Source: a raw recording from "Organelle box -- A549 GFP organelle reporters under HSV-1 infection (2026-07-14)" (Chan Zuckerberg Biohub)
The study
Live A549 human lung adenocarcinoma cells, each well carrying one GFP-tagged organelle marker (six in all), are left uninfected or given mCherry-tagged herpes simplex virus 1 (HSV-1) at MOI 3 and imaged on a spinning-disk confocal.

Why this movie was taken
It is one field of a systematic collection pairing organelle reporters with infection, not chosen for what it shows. The marker is MAP1LC3B (autophagosomes); this is infected well D4. The set has 32 infected fields (wells C4, D4) and 18 uninfected fields (A4, B4); fields of one well may overlap and are not independent replicates. Panels: top left, GFP-MAP1LC3B, maximum projection that may not span the full cell depth; top right, label-free phase, one plane; bottom left, viral mCherry, which reports infected cells, one plane; bottom right, Hoechst (DNA), one plane. Six frames at 0, 3, 6, 9, 12 and 15 h after virus addition; 0.351 µm per pixel. Cells can move, divide or detach unseen between frames. Fluorescence is reduced in size, at fixed contrast with gamma 0.7; the brightest parts can saturate. Bleaching, drift and focus are uncorrected.

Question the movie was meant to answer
Do the MAP1LC3B signal, cell shape, nuclei and viral mCherry change over 15 h after HSV-1 addition, and if so when and in which cells?

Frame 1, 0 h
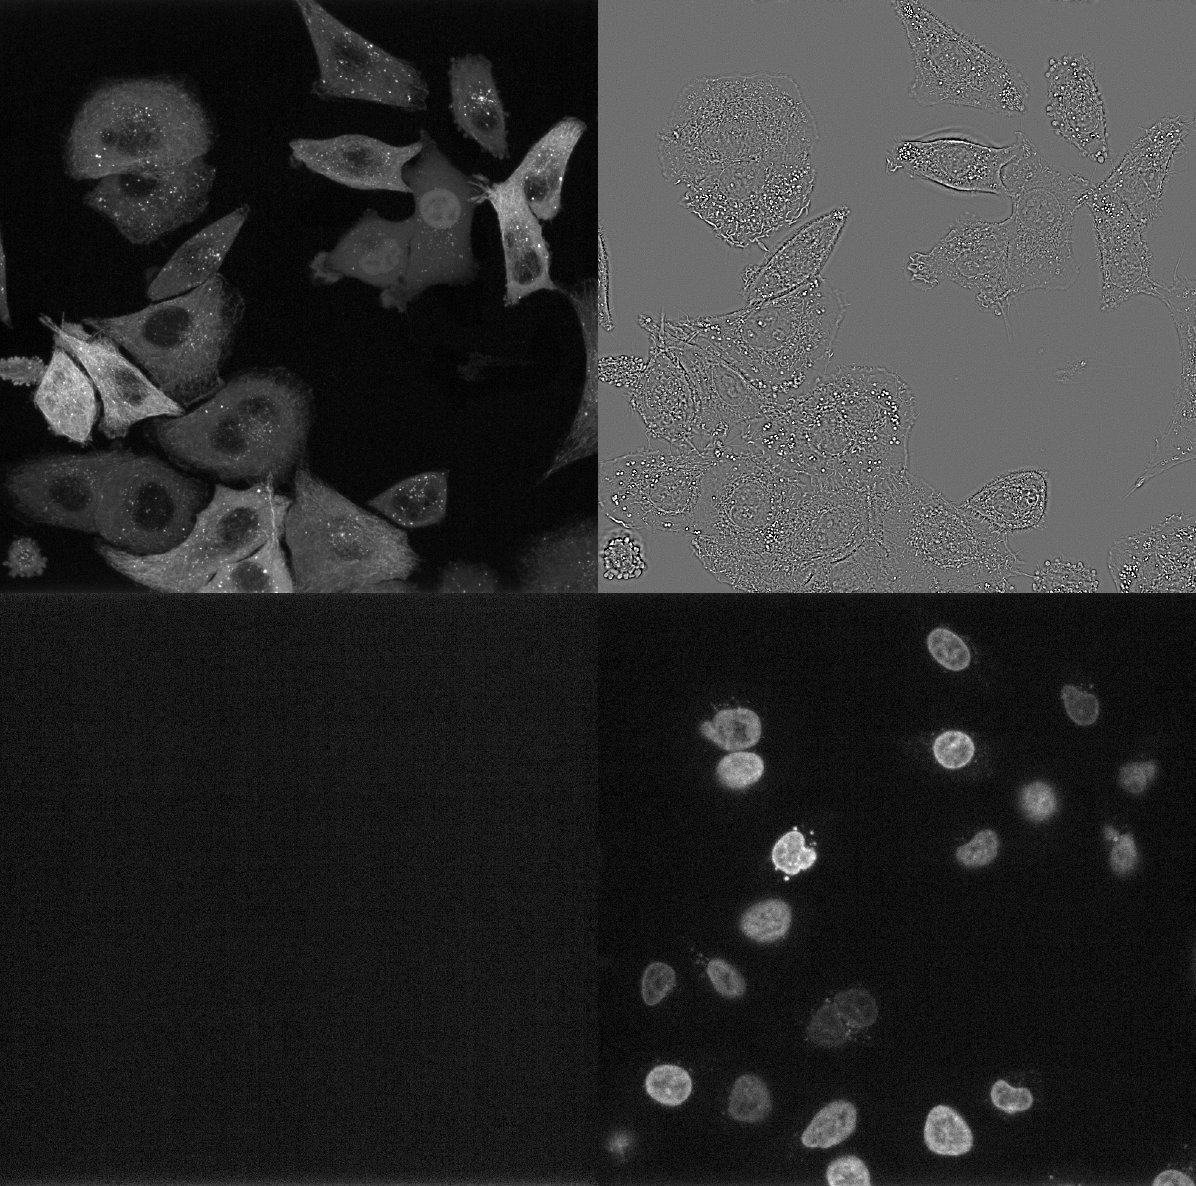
These A549 lung carcinoma cells are at their baseline, with no sign yet of viral gene expression: viral mCherry is indistinguishable from background, as expected at virus addition, before capsids could deliver DNA to nuclei and make detectable reporter. In autophagy, cytosolic LC3B is lipidated onto forming autophagosomes, which fuse with lysosomes. The scattered GFP-MAP1LC3B puncta over a diffuse cytoplasmic pool therefore probably mark basal autophagy, although puncta number alone cannot separate formation from slow clearance. In the brighter cells, fine filaments probably reflect LC3B's known association with microtubules.

Expression differs greatly between cells. Most nuclei exclude the reporter, but two adjoining dim cells in the upper cluster hold more in the nucleus than the cytoplasm, so nuclear LC3B predates any infection effect here.

Most cells are flat, spread and granular, with smooth interphase nuclei; one large cell appears binucleate, its nuclei already dim with a faint rim. A few are already rounded and knobbly, and one spindle cell has a bright, lobed nucleus with DNA-stained specks, so some stress precedes infection.

In other work, HSV-1 ICP34.5 binds Beclin 1 and blocks autophagosome formation in neurons and fibroblasts, but has no effect in some epithelial cells, and early infection often stimulates autophagy [PMC9655901]; infection also remodels nuclei and rounds cells. The film tests whether such changes follow mCherry cell by cell.

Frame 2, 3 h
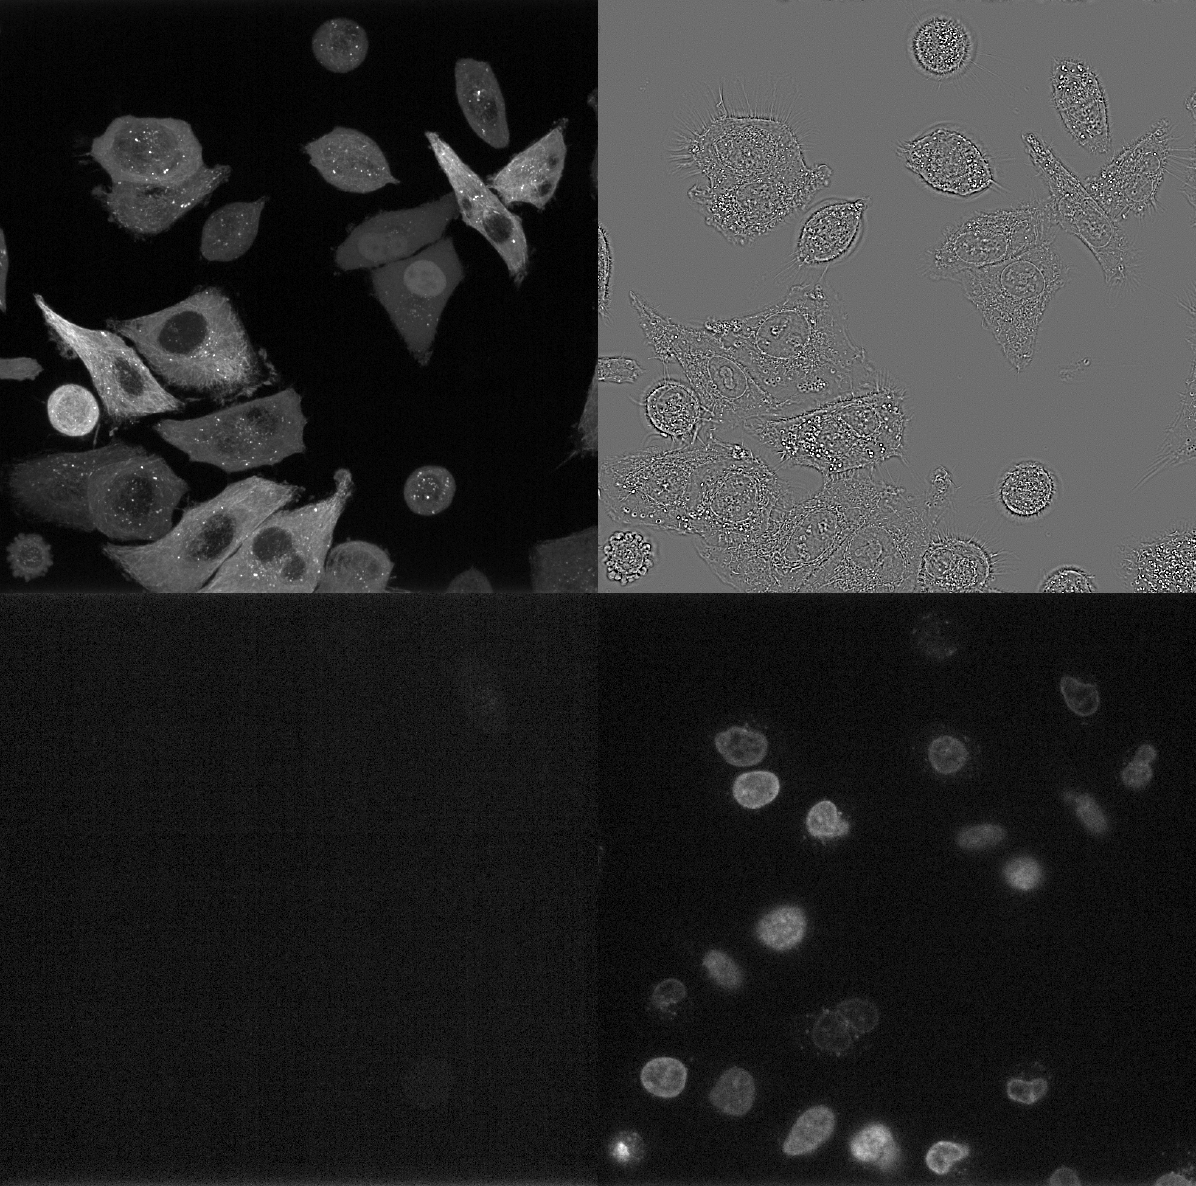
Infection has probably begun to act on these cells. Viral mCherry is only just above background in the spindle cell at the upper right and the isolated small cell that has rounded up, and perhaps in the rounded top cell, so their viral gene expression may be starting, though the signal is near noise.

Shape changes run ahead of it. The top cell, one of the brightest GFP cells at the left and a large cell of the lower cluster have also rounded, and the upper-left pair has pulled in, leaving retraction fibres, so adhesion is being lost. No condensed chromosomes are seen, which argues against mitosis, though the top cell's nucleus has lifted out of the plane. Cells here shrink from about 48% to 39% of the field, whereas in two uninfected fields cells spread further over the same interval, so imaging or handling common to all wells does not explain it. Early viral effects before mCherry is detectable, or a response to the inoculum, could.

In several shrunken cells DNA stain now outlines a dim nuclear rim, suggesting early chromatin marginalization, though rounding also shifts nuclei through the single plane.

LC3B puncta persist without a consistent rise or fall. The bright rounded cell has lost its filaments, probably as its microtubules reorganize or thickness blurs them, while spread neighbours keep theirs.

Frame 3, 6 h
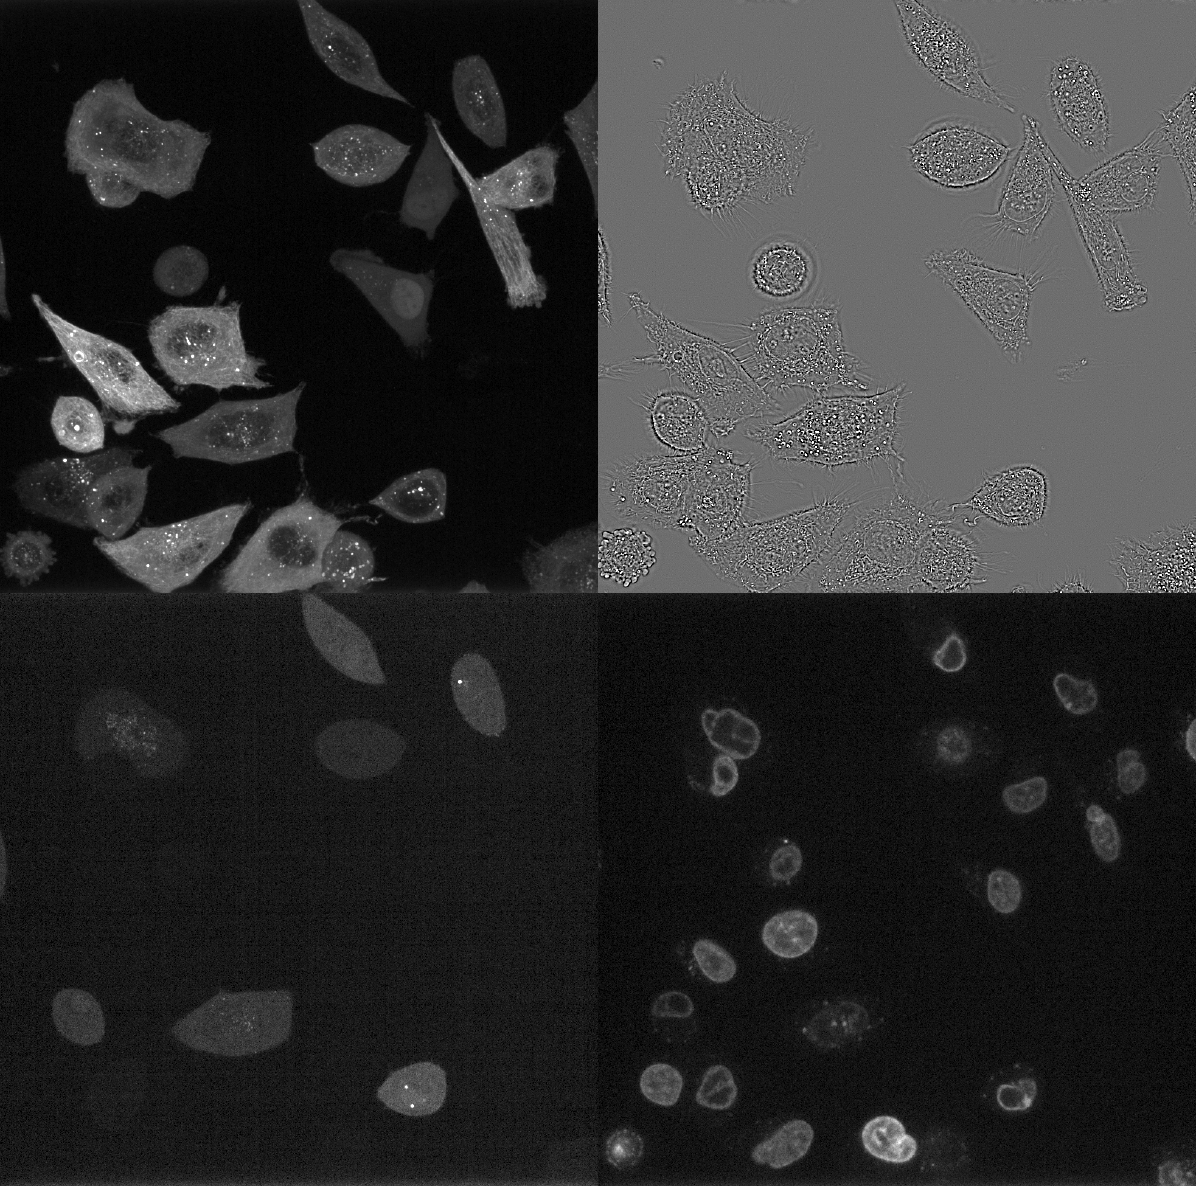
Viral gene expression is now unmistakable, but uneven. Both cells that were barely above background at 3 h have brightened, confirming they were early, and the top cell, the lens-shaped cell, the bright rounded cell, the central binucleate cell and the large upper-left cell have joined them; one of the lower-left pair is just detectable. Diffuse viral mCherry fills these cells, and fine mCherry spots already cluster over the nuclei of the large upper-left and binucleate cells. They could be nuclear assembly sites if the tag is on a structural protein, or aggregates of the tagged protein.

Rounding does not track mCherry. The top cell has re-spread and the isolated cell is elongating while positive, so their 3 h rounding was reversible, not committed cytopathic effect. The small spindle cell whose nucleus carried specks at 0 h has newly rounded, still without clear mCherry.

Several positive cells have hollow, rim-stained nuclei, as expected if viral replication compartments displace chromatin. The small upper-left partner has one too while still without detectable mCherry.

LC3B puncta are brighter or more clustered in several cells, positive and negative, suggesting more autophagosomes or slower clearance. One bright, mCherry-negative cell has an LC3B-lined ring, probably an enlarged autophagic or endolysosomal vacuole.

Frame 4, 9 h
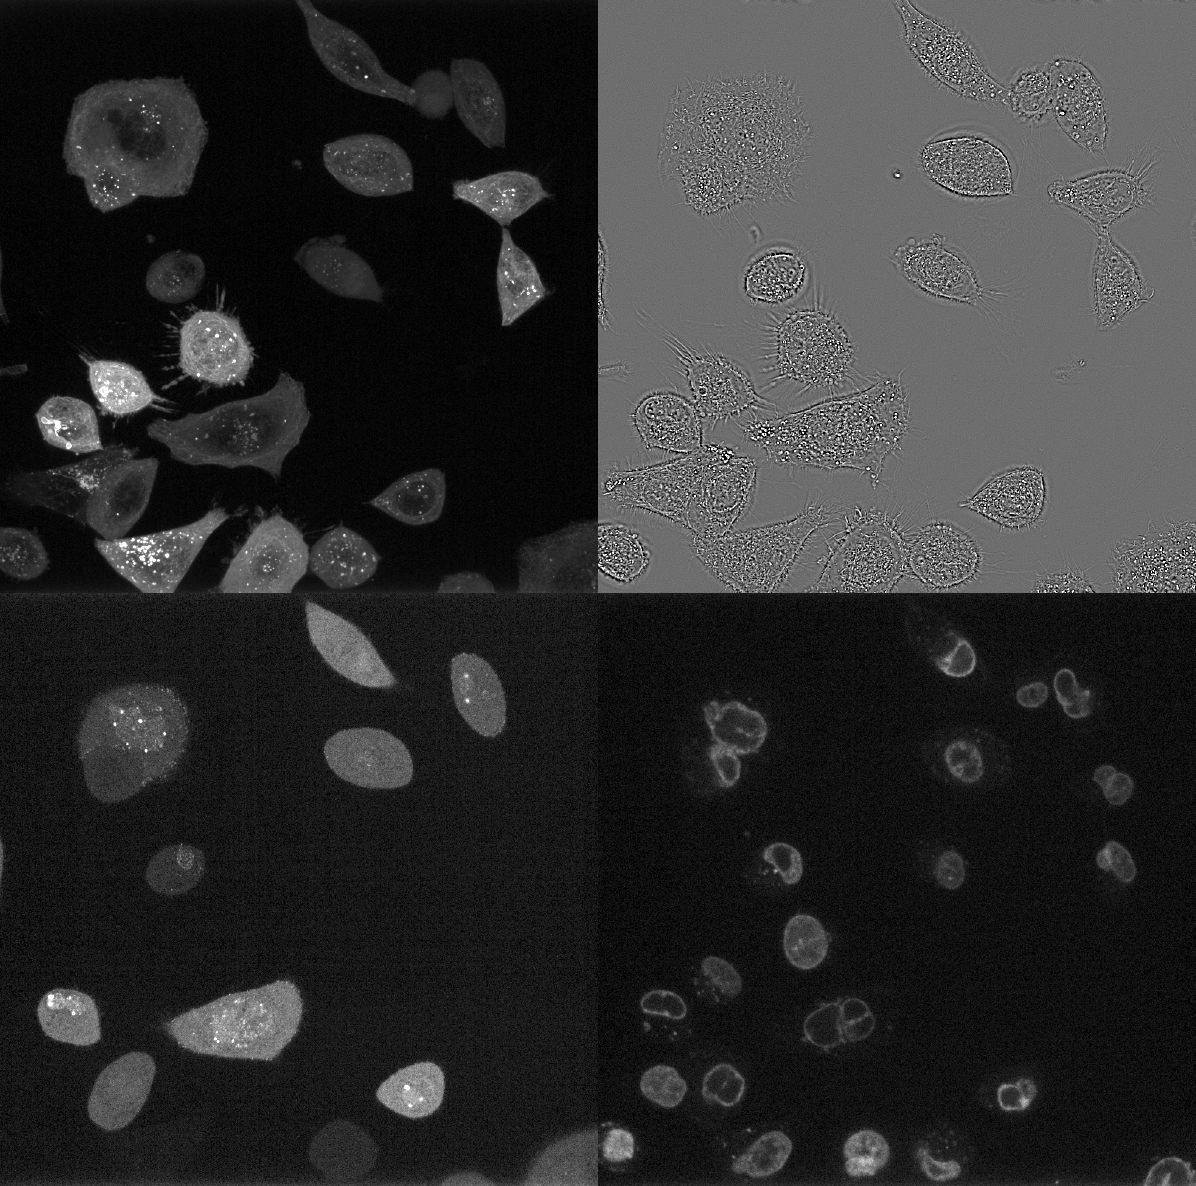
Infection is spreading into late-starting cells and advancing in early ones. Viral mCherry has risen in every cell positive at 6 h and now marks the smooth rounded cell, the small upper-left partner and several bottom-edge cells, just reaching detection in the LC3B-rich one; the lower-left cell at threshold at 6 h is now bright. The upper-left partner had a hollow, rim-stained nucleus at 6 h, so that remodelling probably was infection preceding detectable reporter.

mCherry spots over the nuclei of the upper-left, binucleate, bright rounded and smooth rounded cells are larger or newly distinct, perhaps viral assembly sites if the tag is on a structural protein.

The strongest contraction is in mCherry-negative cells: two bright neighbours have rounded, leaving retraction fibres, while the early positives keep smooth outlines. Early infection or signals from neighbours could explain this; light stress alone is unlikely, because uninfected cells imaged on the same schedule keep spreading.

LC3B puncta intensify in several negative cells, partly because contraction thickens them, and most sharply in the bottom-edge cell whose mCherry is just appearing, so a burst of autophagosome formation or stalled clearance may accompany infection onset. In the positive lens-shaped cell puncta are somewhat dimmer but no fewer, and its diffuse pool dims too, so viral restraint of autophagy is not established. The positive bright rounded cell forms coarse LC3B tubules or rings beside its nucleus.

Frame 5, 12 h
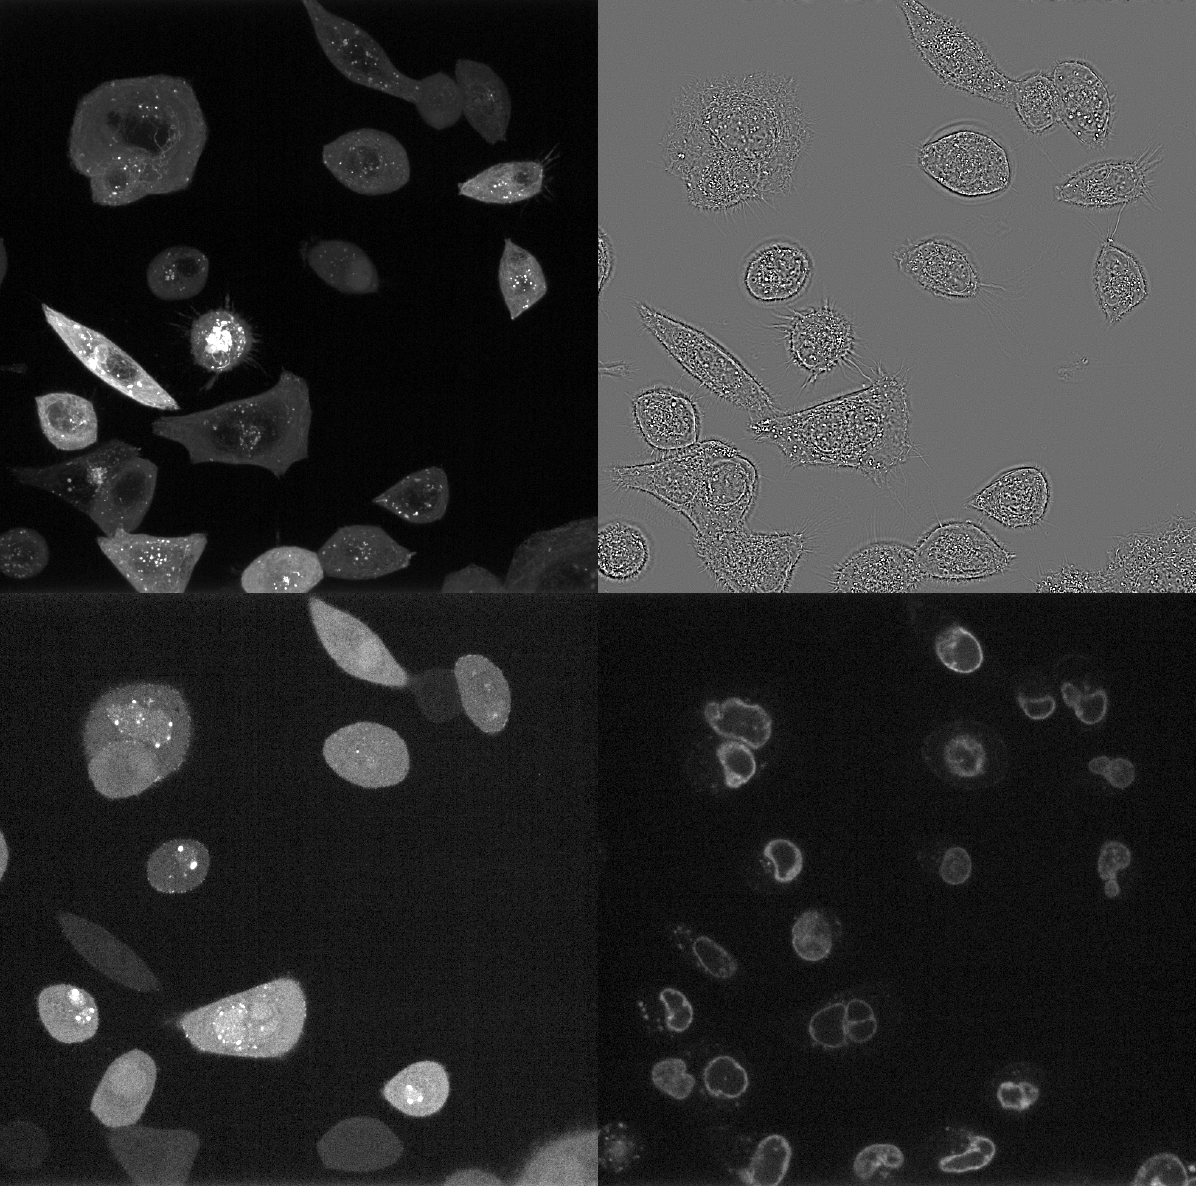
Infection is still recruiting cells while the early positives accumulate more viral product. Viral mCherry is newly faint in the bright cell that had contracted by 9 h, the small cell beside the top cell and the lower-left edge cell, and has climbed well clear of background in the LC3B-rich bottom-edge cell. The first has re-extended into a spindle with a hollow, rim-stained nucleus, so its contraction was reversible and probably early infection. The small cell, probably one of the two that held LC3B in the nucleus at 0 h, also has a rim-stained nucleus now.

Its bright neighbour took the opposite course. Still mCherry-negative, it shrank further and massed LC3B beside its nucleus, with small rings. Blocked clearance, stress-induced autophagy or microtubule-driven gathering could explain this; infection below detection remains possible.

LC3B puncta lose about half their relative brightness in the bottom-edge cell as its mCherry rises, and the coarse tubules in the bright rounded positive cell give way to finer ones. This fits viral restraint of autophagy, though other positives keep puncta, and the large upper-left cell newly shows winding LC3B threads beside its nucleus, perhaps tubulated autophagic membranes or bundled microtubules. Nuclear-region mCherry foci enlarge in the bright rounded, smooth rounded and teardrop cells, consistent with growing viral assemblies or aggregates. The right-hand pair remains mCherry-negative despite retracting apart to a thin strand.

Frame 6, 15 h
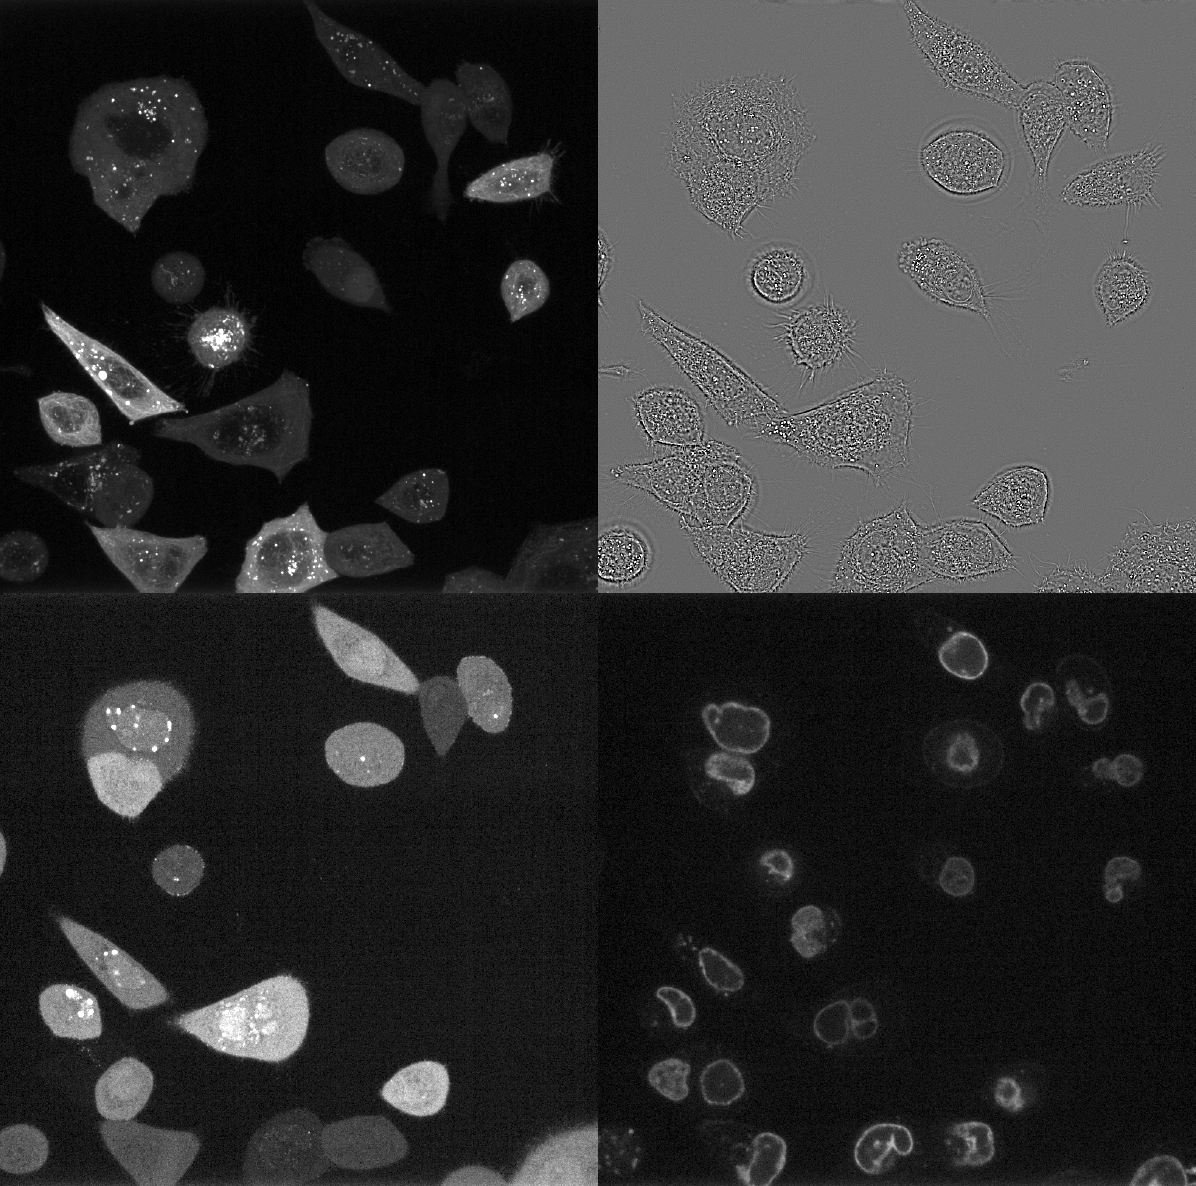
Late-starting cells are catching up, and infection now separates cells more clearly by nucleus than by shape. Viral mCherry climbs steeply in the LC3B-bright spindle cell, which gains nuclear-region foci within one interval, and in the small upper-left partner. Its large neighbour's foci now ring the nuclear edge, consistent with assemblies at the envelope, though aggregates remain possible.

The bright bottom-edge cell turns faintly positive as it spreads, and its nucleus is now a large, hollow, DNA-stained rim. The clearly negative cells, including the spiky LC3B-massed cell and the right-hand pair, keep filled, often lobed nuclei; the remaining lower-left partner also keeps one, with mCherry at the edge of detection. The spiky cell's persistent contraction may be stress or neighbour signalling, but undetected or stalled infection is as plausible, because the neighbouring spindle cell also contracted before its mCherry appeared.

LC3B puncta are conspicuous in the newly positive bottom-edge cell and persist in the spindle cell, so viral restraint of autophagy is not uniform; in the LC3B-rich bottom-edge cell they keep fading as mCherry rises. The lens-shaped cell, an early positive, and the smooth rounded cell, positive since 9 h, round further with smaller nuclear profiles, suggesting late cytopathic change or a focal shift; the latter's foci and mCherry dim too.

